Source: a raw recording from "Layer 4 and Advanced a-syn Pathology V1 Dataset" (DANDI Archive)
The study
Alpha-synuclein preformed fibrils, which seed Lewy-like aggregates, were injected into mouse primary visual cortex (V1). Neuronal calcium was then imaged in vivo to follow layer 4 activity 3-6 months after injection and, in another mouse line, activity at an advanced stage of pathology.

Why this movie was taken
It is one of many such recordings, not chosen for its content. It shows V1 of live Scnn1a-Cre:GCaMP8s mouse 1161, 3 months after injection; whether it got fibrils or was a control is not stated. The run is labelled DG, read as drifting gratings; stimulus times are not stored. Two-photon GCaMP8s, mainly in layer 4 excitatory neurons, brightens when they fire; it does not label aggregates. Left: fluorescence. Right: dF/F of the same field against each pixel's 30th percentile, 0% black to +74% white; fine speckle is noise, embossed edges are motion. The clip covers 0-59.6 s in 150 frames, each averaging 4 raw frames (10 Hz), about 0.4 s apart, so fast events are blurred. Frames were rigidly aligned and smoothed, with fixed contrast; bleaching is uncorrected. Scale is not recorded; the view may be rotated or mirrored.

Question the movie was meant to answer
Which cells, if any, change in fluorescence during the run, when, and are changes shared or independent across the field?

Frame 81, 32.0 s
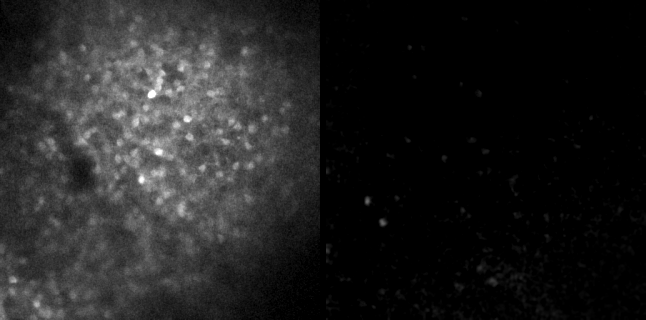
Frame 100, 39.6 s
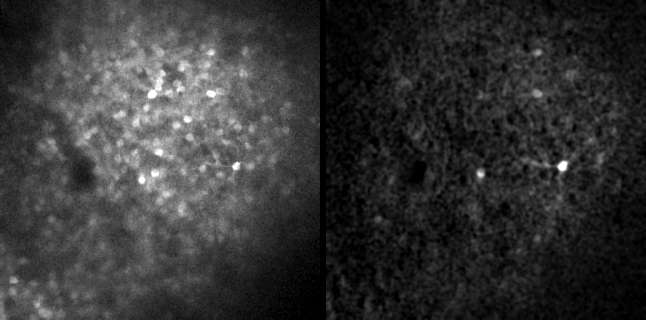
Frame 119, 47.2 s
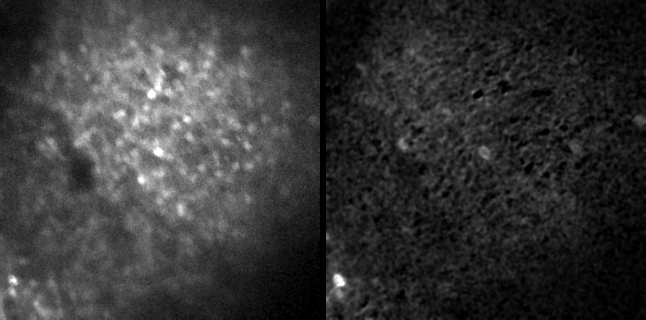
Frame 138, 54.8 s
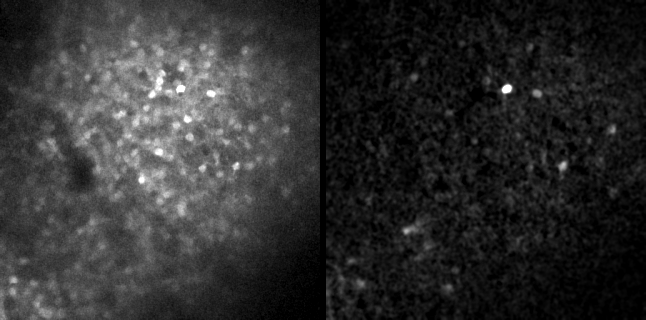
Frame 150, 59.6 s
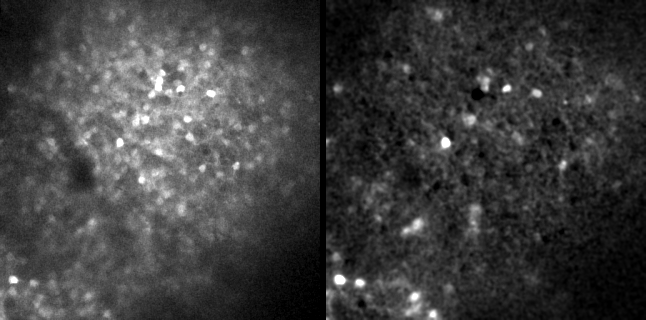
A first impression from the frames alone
One neuron stays elevated for about 20 s after a saturating burst. Seen: the soma is weak at 38.8 s, saturates at 39.6-40.8 s, and is still above baseline in sampled lulls at 44.0, 45.6 and 52.4 s, when surrounding neuropil is nearly black. It is bright again at 54.4-59.6 s. Established: GCaMP8s decays much faster than this after brief firing. Inference: persistent low-rate firing, repeated recruitment, slow calcium clearance or a gradual move into focus could produce it. Altered calcium handling would be interesting in a synuclein study, but this mouse's treatment is unknown and nothing here labels aggregates.

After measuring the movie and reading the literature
Two separate firing bouts, not lasting calcium elevation
A brain cell that seemed to stay lit for 20 seconds after a strong burst had faded to within about 5% of its resting brightness some 9 seconds after it began, and then became active again, as it had done earlier in the recording.

Cause cannot be tested here: there are no spikes, stimulus times, treatment labels or aggregate label. What can be tested is whether one neuron, of 97 active regions in one movie, stayed elevated for about 20 s. It did not.

After linearising contrast, aligning frames and subtracting neuropil, the soma is about 81% above baseline in its burst, 27% at 43.6-45.6 s, 9% at 46-47.6 s and 5% at 48-48.8 s. By then 94% of the burst signal is gone. A second bout with its own peaks starts near 49.2 s. The reader's frames at 44.0 and 45.6 s lie on the decay, and 52.4 s lies inside the second bout; the trough was not sampled. The trough survives 45 combinations of region and neuropil weight. It is short, and its residue is above all this cell's quiet windows, though close to the 4.1% that the decay predicts. So the return is near-complete, not perfect. Focus drift is not supported: soma width, position and field sharpness hardly change.

Part of the observation stands. This is the most persistently active region of 97 after 38.8 s and the only one active for at least 84% of 21 s after a quiet spell. The same pattern occurs in 7 of 447 regions in the five other movies, four of which have at least one.

The tail is slower than after this cell's earlier bouts (2.0-2.2 s against 0.7-0.8 s), and one of those was also large, which counts against size as the whole explanation. Yet 14 of 15 large bouts from other cells in the movie decay more slowly than this one by the same method, and decay lengthens with size in five of six movies. Tapering spikes, calcium load and slower clearance cannot be separated; choosing among them is inference.

Processing matters. Four-frame averaging and the 60 s excerpt cannot create the bouts, but they hide spikes, cut off the second bout and limit the baseline. Clipping lowers the burst peak. The percentile display and sparse sampling created the impression of one long elevation.

The nearest paper opened, PMC8643497, reports unaltered transient decay after fibril seeding in somatosensory cortex, so slow clearance is not the default reading. The jGCaMP8 paper calls jGCaMP8s slow-decaying and says it saturates early in spike trains. No source paper was found. Nothing here bears on synuclein, and nothing is left as new. Conclusion: repeated recruitment of one active cell, with an ordinary tail.

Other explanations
1. Slow or impaired calcium clearance (about 8%). For: tau 2.0-2.2 s against 0.7-0.8 s after three earlier bouts of this cell. Against: it cannot make the second bout's fresh peaks; the decay is faster than 14 of 15 large bouts from other cells. A 2.4-fold or greater slowing between a cell's smallest and largest bout occurs in 8 of 26 cells here (count includes this cell if it qualified). Not excluded.

2. Low-rate firing through the tail (43-47 s). Probably contributes and cannot be separated at this sampling. It would have to fall to about +5% by 48 s.

3. Axial or lateral drift (about 2%). Gaussian width 2.55 px before, 2.45-2.86 after; centre moves under 1 px; field sharpness 0.148-0.163. ROIs within 20 px change by about 5 percentage points or less at the trough, but two further off change more: (156,216) by -8 and (168,201) by +9 points, the latter then +18% later. The largest alignment loss, at 22-25 s, is outside the event.

4. Neuropil contamination (about 1%). The annulus is below its median at 44-46 s while the soma is up.

5. Display artefact: percentile baseline, clipped white and sparsely sampled frames joined two real bouts into one apparent elevation. This accounts for the first reader's impression, not for the fluorescence.

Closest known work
PMC8643497 (opened, passages read), the nearest: two-photon GCaMP6s in S1 layer 2/3, 9 months after striatal fibril seeding. Same: fibril model, cortical single-neuron calcium at 10 Hz, decay times. It found hyperreactivity and larger transients but unaltered decay of isolated transients, and cites slower decay in alpha-synuclein transgenics. Differs: area, layer, indicator, known controls. Left as new here: nothing beyond one example of a cell with two close bouts.

PMC10060165 (opened, passages read): describes jGCaMP8s as slow-decay and sensitive, saturating at fewer spikes than jGCaMP7; plots half-decay after visual stimuli (caption seen, values and figure not seen). Differs: no synuclein.

PMC7092962 (abstract only): layer 4 of mouse V1 is more responsive to gratings, with larger responses. PMC10523504 (abstract only): jGCaMP8 photoswitching; not tested here.

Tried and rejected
First ROI offset by about 3 px, recentred. Decay fit with a free constant gave a small, insignificant offset (15-19 +/- 13-22 units). No dominant neuropil period (largest 11% of power), so stimulus locking stays untested. Shared drive: best partner ROI (93,211) r 0.67, active at 40-43 and 54-60 s; above all 121 circular-shift nulls of the best-partner r (median 0.42, 95th percentile 0.60). This was found after the fact, in one pair, and neuropil fluctuations shared across the field could add to it. Automatic ROIs were not checked one by one; bout counts depend on a 30th-percentile baseline, which is weak for rec_16239009. Bouts still on at clip end were left out of decay fits.

